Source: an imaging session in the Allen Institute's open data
# A nearly silent visual cortex neuron, seen to fire only while the mouse rested

For 72 minutes, one neuron in a mouse's primary visual cortex received more than two thousand gratings, a film and long stretches of visual motion produced by the animal's own running. Its membrane voltage shows that it registered all of these. None of them reliably made it fire. The cell produced just five very large depolarisations, some crowned with spikes, and all five came after the mouse had been still for at least 16 seconds.

A method that records only spikes would have passed over this neuron. Below threshold, it had a receptive field, weak preferences among gratings, a dendrite with a bias of its own, and a response to interrupted visual flow that resembles a prediction error. All of these were small beside the slow waves that built up in the cell whenever the mouse stopped moving.

## The cell and the experiment

The cell body, or soma, lay about 150 µm deep, in layer 2/3. Its spiny dendrites suggest an excitatory pyramidal neuron. Such cells are known to fire sparsely, and to combine input from the eyes with signals about movement and arousal. One influential theory holds that they compare the visual motion that running should cause with the motion that actually arrives, and report the difference.

The neuron carried the fluorescent voltage indicator ASAP7y. A two-photon microscope followed the soma and six stretches of dendrite at once, roughly 40 to 120 µm from the soma in a straight line. The indicator dims as the membrane depolarises, that is, as it moves towards firing. Voltages below are percentage changes in fluorescence, with positive meaning depolarised. They cannot be converted to millivolts. Values after ± and the error bands in the figures are standard errors.

The mouse, a six-month-old male, was head-fixed on a wheel and had no task. The session was logged as day 1. The animal moved for 34% of the time, in bouts separated by rests of up to 215 seconds. For 26 minutes the wheel drove a striped grating across the screen. Occasionally, for a third of a second, this flow was frozen, blanked or replaced by a grating rotated by 45° or 90° and drifting at a fixed speed. Later, a prerecorded flow with the same interruptions played regardless of what the mouse did. Other blocks showed gratings drifting in 14 directions, small patches, and a five-minute film of an artificial "zebra" pattern, played twice.

## The cell's few large events belonged to rest

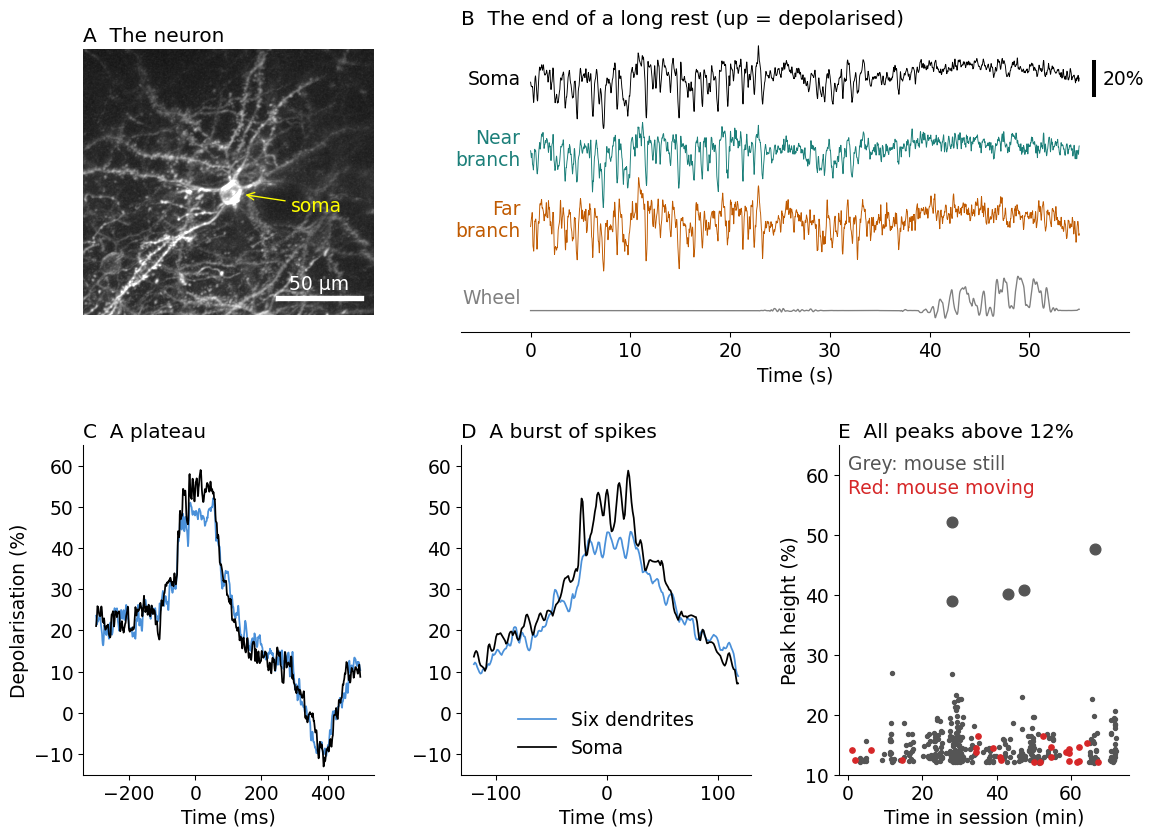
The soma's five large events reached 39 to 52% above the surrounding baseline, leaving aside the tips of spikes, and the next largest peak was 27% (panel E). Two of the five were less than a second apart, so there were really four episodes. At least three events carried distinct spikes. One was a burst of five spikes in 42 ms (D), and another event held a plateau for about 110 ms (C). Every event appeared in all six dendrites, at 24 to 52%, which supports their belonging to this one cell.

The events began 16 to 110 seconds into a rest, a condition that covered about a third of the session. They had no common visual trigger. Two came while the grating stood motionless, and one during the film, at a moment that evoked nothing in the other showing. The other two fell in blank gaps where a grating had been left out of a series, but at very different delays, and the other 182 such gaps passed without one.

Four episodes are few, but smaller peaks followed the same rule. All 40 peaks above 18% occurred during stillness, and in 24 minutes of movement the soma never exceeded 17%. Counting a small steady shift during running raises that ceiling to 20%, still only half the height of the large events.

The recording blurs fast signals, so some single spikes could have been missed. There was no sign of many hidden ones, however. Brief spike-like deflections near the noise limit were no more common upwards than downwards (27 against 33).

This cell probably sat far below threshold and reached it only when many inputs arrived together, as they do in resting cortex. The plateau suggests that regenerative dendritic currents, through calcium channels or NMDA receptors, then took over. That is a guess from its shape.

## Slow waves took a minute to build and seconds to vanish

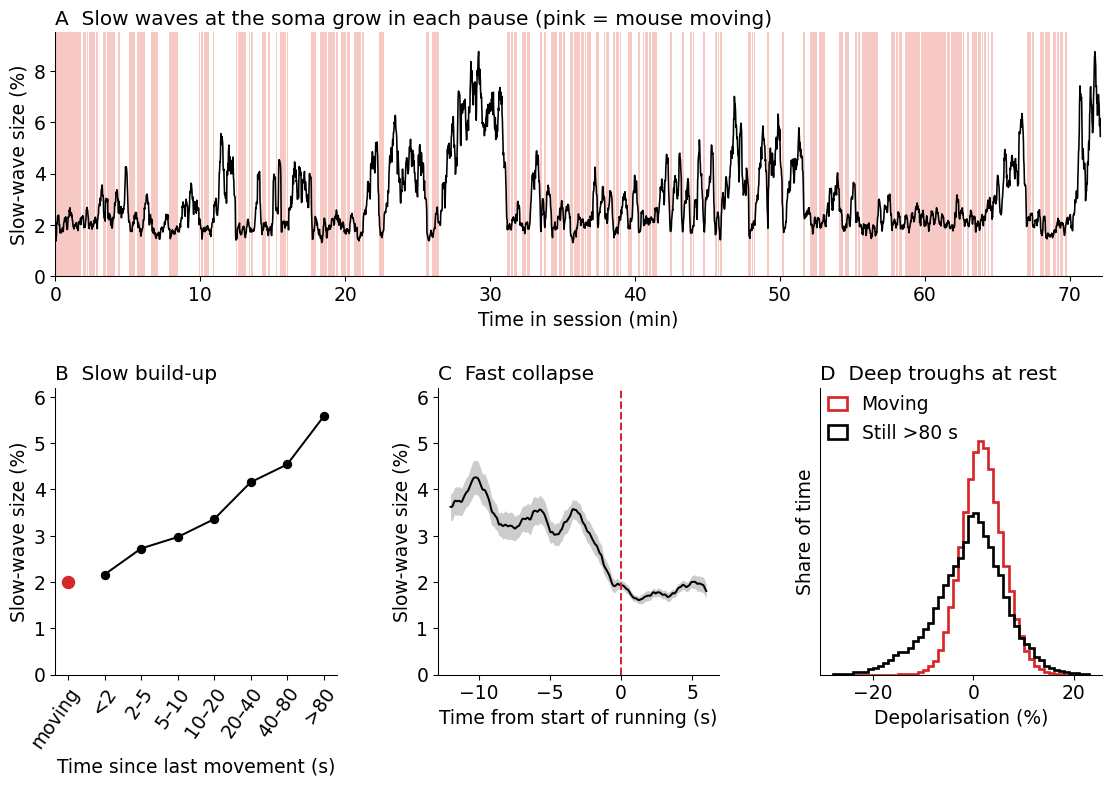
The neuron did not simply switch between a running state and a resting state. Its slow waves, measured as the root-mean-square fluctuation between 0.5 and 4 Hz, were 2.0% during movement and only 2.2% in the first two seconds of stillness. They grew to 3.0% after 5 to 10 seconds, 4.2% after 20 to 40 seconds, and 5.6% beyond 80 seconds (B). That last value is nearly eight times the variance seen during movement, although the seven long rests behind it ranged from 3.0 to 6.6%.

The growth happened within individual rests (A). In 17 of the 21 rests longer than 35 seconds, the waves were larger at 20 to 30 seconds than at 2 to 10 seconds. During stillness, wave size followed the time since the last movement (rank correlation 0.50) far better than the time since the session began (0.11), so fading of the indicator does not explain it.

The waves were irregular, with most of their power near or below 1 Hz, and they were lopsided (D). The membrane repeatedly dropped into troughs lasting about 185 ms. Troughs deeper than 10% came 0.3 times a minute during movement and 34 times a minute late in a rest. Shaking of the brain would predict the opposite pattern.

The return was abrupt. At all 32 running starts that followed a long rest, the waves shrank, on average from 3.8% to 1.8% within the first two seconds (C). The decline began a second or two before running proper, about when the wheel first twitched. The soma was also 3.1% more depolarised during running than at rest. This steady shift is less certain, because two dendrites did not show it and tissue displacement or blood flow could contribute.

The troughs probably mark moments when the surrounding network falls quiet and withdraws its input. Other work offers a reason for the slow build-up. Cholinergic axons in mouse cortex become active before walking, stay active throughout, and quieten slowly afterwards as the pupil constricts (Reimer and colleagues, 2016). A gradual loss of such arousing input would fit this cell well. No pupil measurement was available, and the mouse may have been drowsy in its longest rests.

## The dendrites and soma mostly shared one voltage

After 20 seconds of rest, a single common signal accounted for about 90% of the slow fluctuation across the seven sites. Each dendrite correlated with the soma at 0.84 to 0.94, and its waves were 0.89 to 1.15 times as large. The dendrites led the soma by 2 to 6 ms, as expected if current enters through the branches and then charges the cell body. During movement the common share fell to 64%, probably because the large shared waves had gone while local input and measurement noise remained.

What the branches did not share with the soma still had structure. Two branches on the same side of the cell departed from the soma together (correlation 0.52). Two on opposite sides departed in opposite directions (−0.46), even during rest. Such a seesaw is expected if the soma averages its branches, so that when one side of the tree is above the average another must be below it. Small movements of the tissue could produce a similar pattern and cannot be excluded.

Because the sites were so alike, one of them told nearly as much as seven. On single held-out trials, the soma identified which of 14 drift directions had been shown 15% of the time, against 7% by chance. All seven sites together reached 16%. Behaviour was easier to read. Given two seconds of stillness and two seconds of movement, the soma's waves were larger in the still sample 83% of the time, and any single dendrite did about as well (79 to 84%).

## Vision moved the membrane by a few per cent

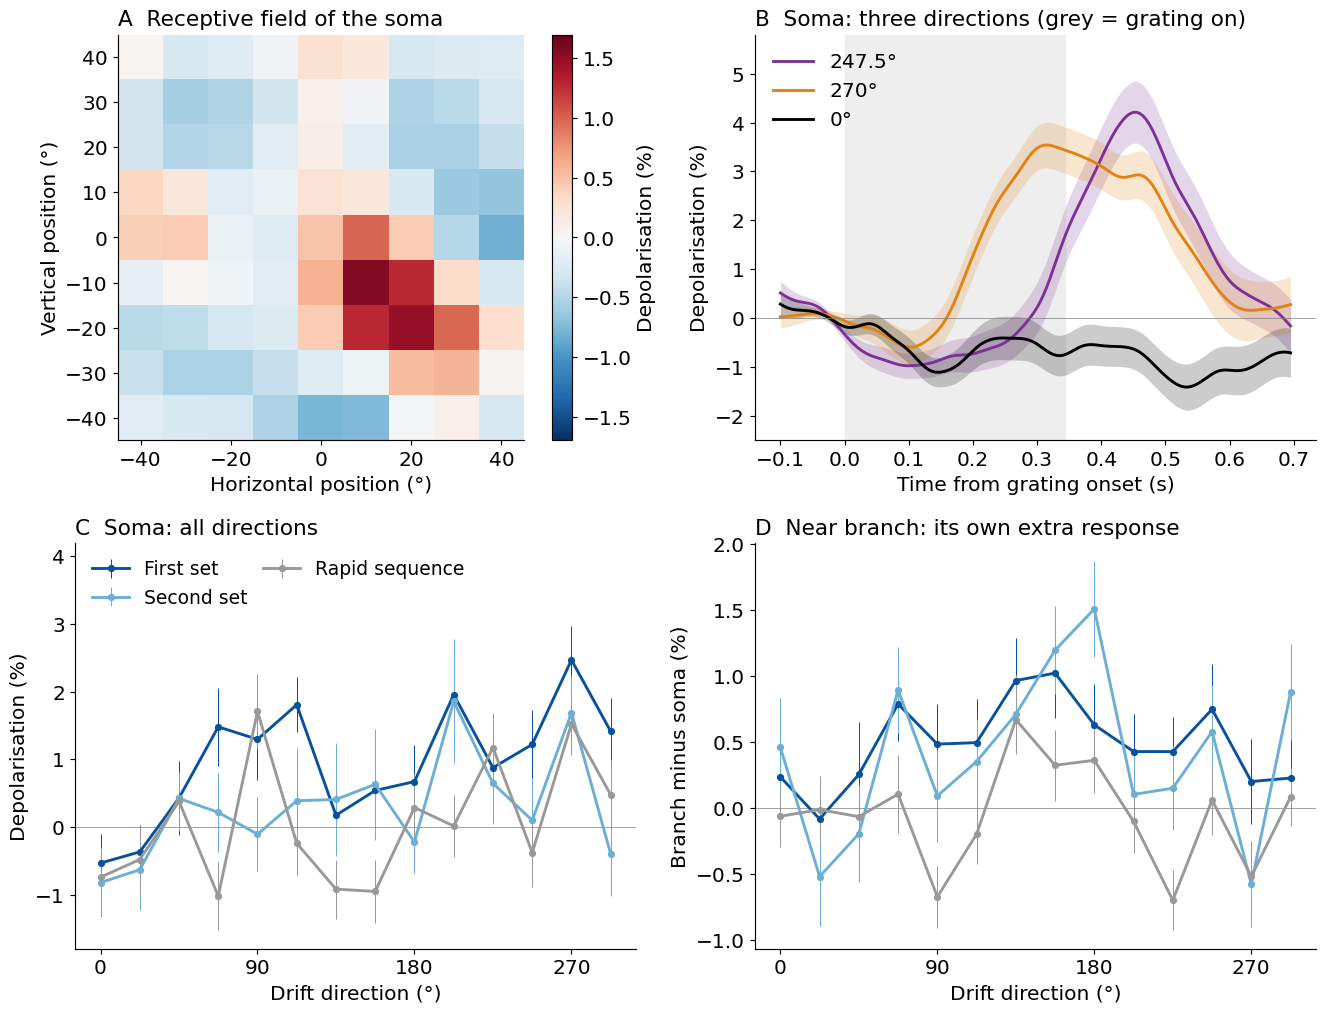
The soma had one receptive field, centred about 20° from the middle of the screen (A). It was roughly 30° across, including the blur of the 20° test patches and of smoothing the map. All six dendrites responded to the same region, with centres within about 7° of the soma's.

Full-screen gratings revealed weak and uneven preferences (C). Averaged over the response, the 270° grating depolarised the soma by 2.2 ± 0.4%, and the 202.5° grating did nearly as well. The 0° grating, which had the orientation later linked to the wheel, gave the lowest response, −0.7 ± 0.3%. A broad preference for the 90°–270° axis of drift was clear in the first set of trials but not in a second set half an hour later. The detailed pattern across directions and time did recur (correlation 0.58), although the mean response fell from 1.1% to 0.4%. Running did not enlarge the mean response, which was 0.6% during movement and 0.7% during stillness. A grating left out of a slow series evoked nothing measurable on average (−0.2 ± 0.4%, 114 omissions).

Neighbouring directions could have very different timing (B). The response to 270° peaked at 315 ms. The response to 247.5° peaked at 455 ms, after the grating had gone. The soma also rose and fell with each passing stripe of a continuously moving grating. Both features suggest input like that of a classical simple cell, which is excited when light and dark bars reach particular parts of its field. The late peak may therefore be a delayed response to the last stripe. Each grating always started in the same position and drifted less than one full cycle, so the cell's preferences may reflect where the bars fell as much as their direction.

Even the best average grating response peaked at only 4.2%, about a tenth of the height of the events that carried spikes. The film also had a real but weak hold on the cell, with a correlation of 0.21 between showings. Large gratings are known to recruit inhibition from the surround of the receptive field, and this neuron may never have been shown the stimulus that suits it.

## One branch had a small bias of its own

The dendrite nearest the soma, about 40 µm away, mostly shared the soma's preferences (correlation about 0.85), but it also carried a visual signal that the soma's voltage did not explain (D). In the first set of gratings, this extra depolarisation was slightly larger for directions from 135° to 180°, which moved the soma little. The same directions stood out in the second set and in a later rapid sequence of gratings, exceeding the others by 0.9% and 0.6% (both p < 0.001). In those trials the bias held when the mouse was still, and the branch's private signal also repeated weakly between the two showings of the film.

The other branches were less distinctive. One exaggerated the soma's own preference. The farthest, about 120 µm out, depolarised 1.0 ± 0.1% more than the soma predicted, with no orientation preference in the excess. The remaining three showed no convincing tuning of their own.

Synapses on a single cortical neuron are known to have varied preferences. A local group of similarly tuned synapses would raise the voltage of its own branch and be diluted on the way to the soma, which is the probable explanation here. A labelled fibre from another neuron passing through the same spot could also produce it.

## Interrupted flow depolarised the cell, but so did an ordinary stop

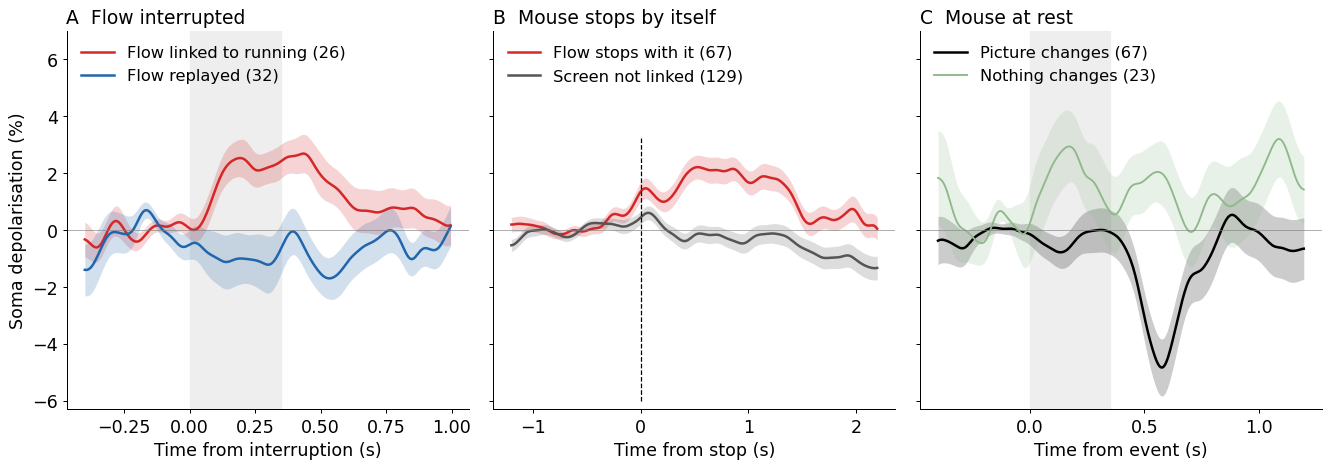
Of the 140 interruptions in the wheel-linked block, only 26 caught the mouse in sustained running. These depolarised the soma by 2.4 ± 0.5% between 0.1 and 0.45 seconds after onset (A). Twenty of the 26 responses were positive, and random moments of running gave no change (p < 0.001). All six dendrites took part, at 2.4 to 4.3%. Freezing, blanking and rotating the grating each gave 1.8 to 3.4%, with too few trials to tell them apart. The rotations brought in gratings that suited the cell better anyway, but freezes and blanks alone still gave 2.2 ± 0.8%. The response was the same whether or not the mouse slowed down.

The same interruptions did not depolarise the cell during replayed flow (−0.8 ± 0.8%, 32 events), even on the nine occasions when the mouse happened to be running (−1.3 ± 0.9%). So far, the neuron behaves as a detector of mismatch between action and vision should.

Two observations complicate that reading. First, when the mouse stopped of its own accord and the grating stopped with it, the soma depolarised almost as much, by 1.9 ± 0.4% over 67 stops (B). Nothing about these stops violated the link between wheel and screen. The 129 stops in blocks without that link gave −0.3 ± 0.3% overall, although one such block, with ten stops, gave 2.1%.

Second, the cell did not cancel the detailed visual consequences of running. At two stripes per second, its voltage followed the stripes with an amplitude of 0.85% when the mouse generated the motion and 0.81% when the motion was replayed, with the same timing. At three per second, self-generated stripes had the larger effect (0.6% against 0.3%).

A simple mechanism could cover most of this. Running may supply a slowly fading excitation, while fast flow of this non-preferred grating supplies inhibition. Removing the flow for any reason would then uncover the excitation. The replay supports the visual half of this idea. Brief speed-ups hyperpolarised the soma by 0.7 ± 0.2% for each extra stripe per second, whether the mouse was moving or still, although slower changes in speed had no reliable effect. Electrode recordings have described opposing motor and visual influences in layer 2/3 (Jordan and Keller, 2020), and other work has shown that ordinary stimulus selectivity, enhanced by running, can produce mismatch-like responses (Muzzu and Saleem, 2021).

This session cannot decide between those accounts and a true prediction error. Release from inhibition should also have depolarised the cell when the replay was interrupted, and it did not. But the replay was slower than the self-generated flow, 1.9 against 3.5 stripes per second before the interruptions, and it came later in the session. Either difference could have weakened the response.

## At rest, a brief visual change sometimes ended in a trough

When the mouse was still, the wheel-linked grating stood still too, and blanking it or swapping it for a rotated, drifting one had quite a different effect (C). Averaged over these changes, the soma showed no net response while they lasted. It then hyperpolarised, reaching its lowest point about 230 ms after the original grating returned. The dip averaged −3.7 ± 0.9% over 67 events and was similar in every dendrite. It persisted in trials with no wheel movement afterwards, and it was absent after the same changes during running (+0.5 ± 0.7%, 19 events).

Freezing an already motionless grating changes nothing on the screen, and those 23 events produced no dip. Their average wanders upwards by an amount within the range of chance, which shows how noisy the resting membrane is. Not every visual change was effective, either. In a later block, a repeatedly presented 0° grating left only a small dip in the resting cell (−1.1 ± 0.6%).

The large dip had roughly the duration of a spontaneous trough, and it occurred on only some trials. A trough deeper than 10% followed 33% of the visual changes, compared with 14% of random resting moments. A plausible guess is that a visual jolt recruits inhibition that tips the resting network into one of its silent periods, whereas the aroused network resists. Because every change lasted the same time, the dip could be tied to either its start or its end.

## What this neuron suggests

This is one cell in one mouse, and it cannot say how common such neurons are. It does show that a neuron can carry a receptive field, preferences among gratings and a mismatch-like signal while apparently passing none of them on. It also shows that "stationary" covers very different conditions, since two seconds and two minutes after a run the same membrane behaved quite differently. Running may have raised this cell's average voltage, but it removed the large swings, and only amid those swings was the cell seen to fire.

